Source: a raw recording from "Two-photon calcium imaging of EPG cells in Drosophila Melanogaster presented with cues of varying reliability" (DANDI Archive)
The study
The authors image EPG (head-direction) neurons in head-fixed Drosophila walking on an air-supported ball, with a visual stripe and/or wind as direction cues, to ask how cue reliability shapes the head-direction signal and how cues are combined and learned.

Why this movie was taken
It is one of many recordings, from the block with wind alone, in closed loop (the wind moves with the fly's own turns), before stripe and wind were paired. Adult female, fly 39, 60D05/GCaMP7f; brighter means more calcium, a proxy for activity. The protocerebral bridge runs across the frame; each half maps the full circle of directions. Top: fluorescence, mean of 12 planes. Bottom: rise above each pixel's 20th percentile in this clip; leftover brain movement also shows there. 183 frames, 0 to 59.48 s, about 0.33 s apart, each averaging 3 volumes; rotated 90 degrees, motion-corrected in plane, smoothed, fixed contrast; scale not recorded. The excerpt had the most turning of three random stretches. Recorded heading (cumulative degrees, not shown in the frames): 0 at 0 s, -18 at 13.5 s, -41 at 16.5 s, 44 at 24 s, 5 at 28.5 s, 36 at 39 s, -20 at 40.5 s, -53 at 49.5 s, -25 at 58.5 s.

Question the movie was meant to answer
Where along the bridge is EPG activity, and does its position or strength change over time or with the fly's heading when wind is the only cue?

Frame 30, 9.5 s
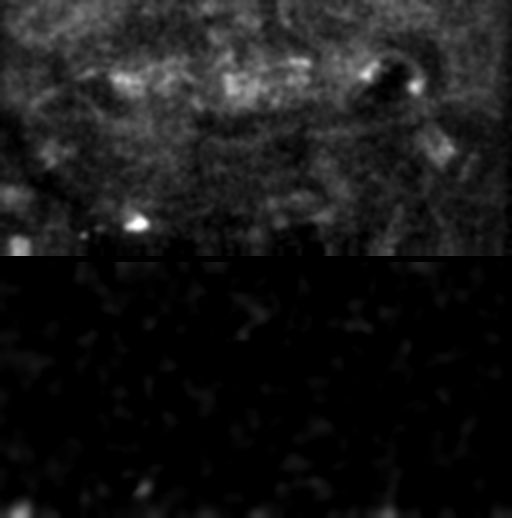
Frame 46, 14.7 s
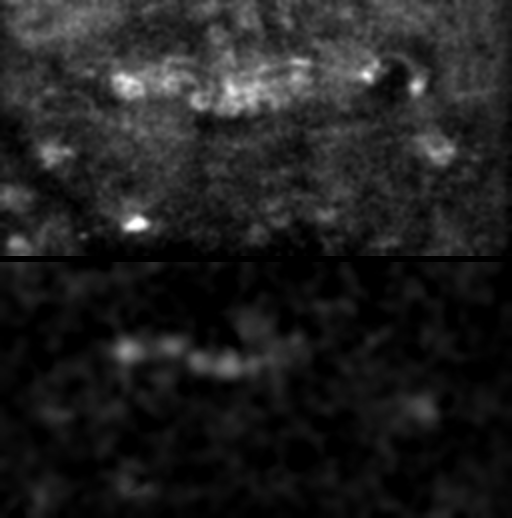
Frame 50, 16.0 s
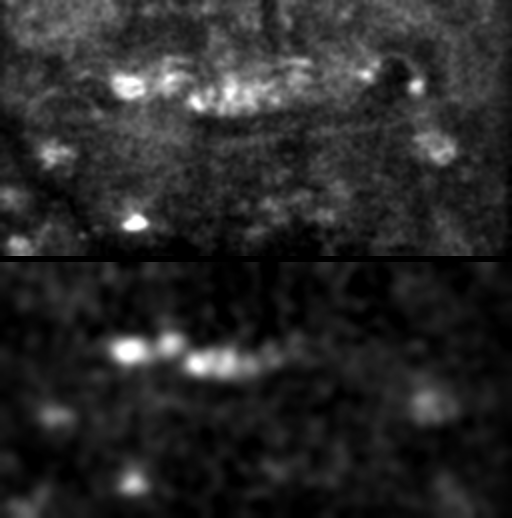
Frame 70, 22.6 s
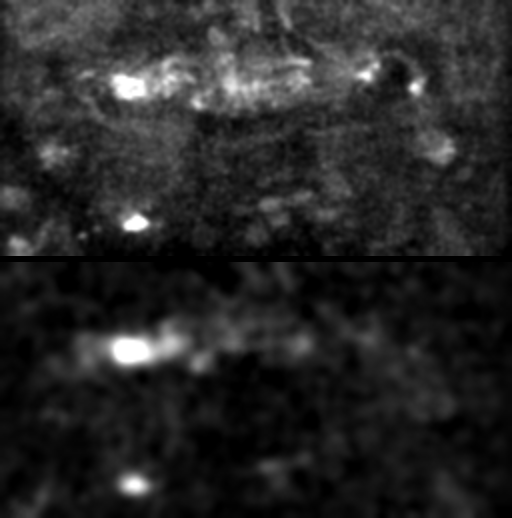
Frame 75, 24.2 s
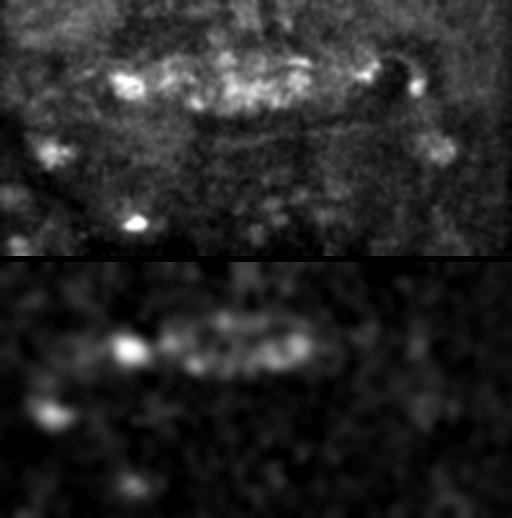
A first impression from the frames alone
After the long silence the lead alternates between two bump sites before one wins. The outer patch is slightly ahead or level with the medial columns at 14.7 s. The medial columns lead at 15.0 s, the outer patch at 16.0 s, the medial stretch again at 17.0 s (reaching across the midline, with the first half's lateral end lit), and the outer patch again at 18.6 s. The notes describe a build-up and then an outward slide, but the return of the medial lead at 17.0 s fits two competing positions better than one monotonic slide. At 17.0 s the spot below the bridge stays bright while the outer patch is weaker, so simple loss of focus on that side is not a full explanation. Inference: without a strong visual anchor, the ring may switch between two candidate directions until inhibition selects one.

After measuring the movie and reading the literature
Waking compass signal wobbles; two sites not shown
When one fly's compass neurons lit up again after a quiet spell, the activity shifted briefly inward and then outward along the bridge, but the recording gives no sign of two separate peaks and cannot tell a wobbling single peak from a mixture of two.

EPG neurons form a ring that the bridge lays out twice, so one heading bump appears on both sides, and innermost columns are ring neighbours of outermost ones (established; one bump per side in PMC5440168). The movie agrees: the left lateral end follows the column right of midline (r = 0.95), the right lateral end the column left of it (r = 0.93). The 17.0 s picture, medial activity across the midline with a lateral end lit, is one ring position.

What is seen, in one event in one fly: after the silence activity lay medially (15.0 s), moved outward (16.0 s), came back inward (17.0-17.3 s) and went outward again (18.6 s). The return exceeds frame noise several-fold, so a purely one-way slide is wrong, as the reader said. The outer patch at 16.0 s was, however, no brighter than the medial column P200, and with columns scaled to their own range it exceeds both medial columns in only 1 of 15 frames, the last.

What is not shown: two competing sites. In four scalings 0 of 15 frames have a trough between them; in raw units 3 of 15 do, where the dimmer P170 column is low in every frame. A second bump helps no more than in the clip's other active frames (p = 0.79), but misfit is somewhat larger (10.1 vs 7.7) and the test is weak: a mixture of the two sites resembles one bump at r = 0.953. Two sites are therefore unsupported, not excluded.

The cause is untested. Five of five other movies move leftward with increasing heading at zero lag, and the recorded reversal at 16.5 s would predict inward then outward motion. But within the wobble correlation with heading is only 0.27-0.43, time-shifted headings match the longer window in about 10% of cases, and the clip as a whole shows no significant coupling. A poorly anchored, wandering bump fits about as well; fly 39 wanders on its later restart too. Fly 38's restart shift accompanies a recorded turn and reversal.

Processing could contribute. Averaging 12 planes and three volumes could merge fast alternation, or different depths, into one broad bump; it could hide two states as well as create intermediates. The percentile baseline and clipping from frame 50 distort rank. The excerpt was chosen for most turning, so turns near any event are expected. In-plane motion is negligible; axial motion is open.

The source paper, in passages read, fits one bump and reports wide, poorly tracking bumps in some flies, not restarts. Low interest.

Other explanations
1) Single bump wandering with poor anchoring (about 40%, included above). For: weak heading coupling in this clip; fly 39 also wanders on its later restart; the paper reports flies with wide bumps and poor encoding. Against: the reversal timing roughly fits.
2) Two competing positions (about 12%). For: three frames with large two-bump gain, larger misfit, shallow P170 dips; cannot be excluded because a mixture looks like one bump. Against: in frames 47, 52, 55 fitted positions (0/225, 45/225, 45/210 deg) are not outer-versus-medial (115 and 6 deg); no trough in scaled traces.
3) Axial motion or focus (about 8%). For: diffuse patch at 17.6 s; no z marker. Against: neighbouring columns change in opposite directions while P258 and distant latL move together (event residual r = 0.77).
4) Column brightness and display clipping, as sole cause (about 5%). It explains the apparent outer lead at 16.0 s, not the inward return.

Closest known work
Nearest opened: PMC12321575 (source, opened in part). Same preparation; wide bumps and inaccurate encoding when a cue carries little information for an individual. Differs: block-level averages, not second-scale events after quiet.
PMC5440168 (opened, passages): bridge shows one EPG bump per side, tracking turns in darkness with some drift. Differs: no wind and no restart event in the passages read.
PMC9584540 (abstract only): ring-attractor theory with several bumps, no fly recording of switching.
PMC13450861 (abstract only): model linking fluctuation to uncertainty.
Left as new: only the description of one restart wobble in one fly; no mechanism.

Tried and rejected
Half-bridge Fourier phase with evenly spaced columns: no valid event windows in the main movie; replaced by a nine-ROI ring fit. Zigzag comparison with other epochs: unusable for the same reason. One- versus two-bump fit: positive control weak, so a null there proves little. Onset contrast index: noisy, unused. Turn-driven reading as the lead explanation: weakened after the shifted-heading null and r = 0.27-0.43 in the wobble itself.

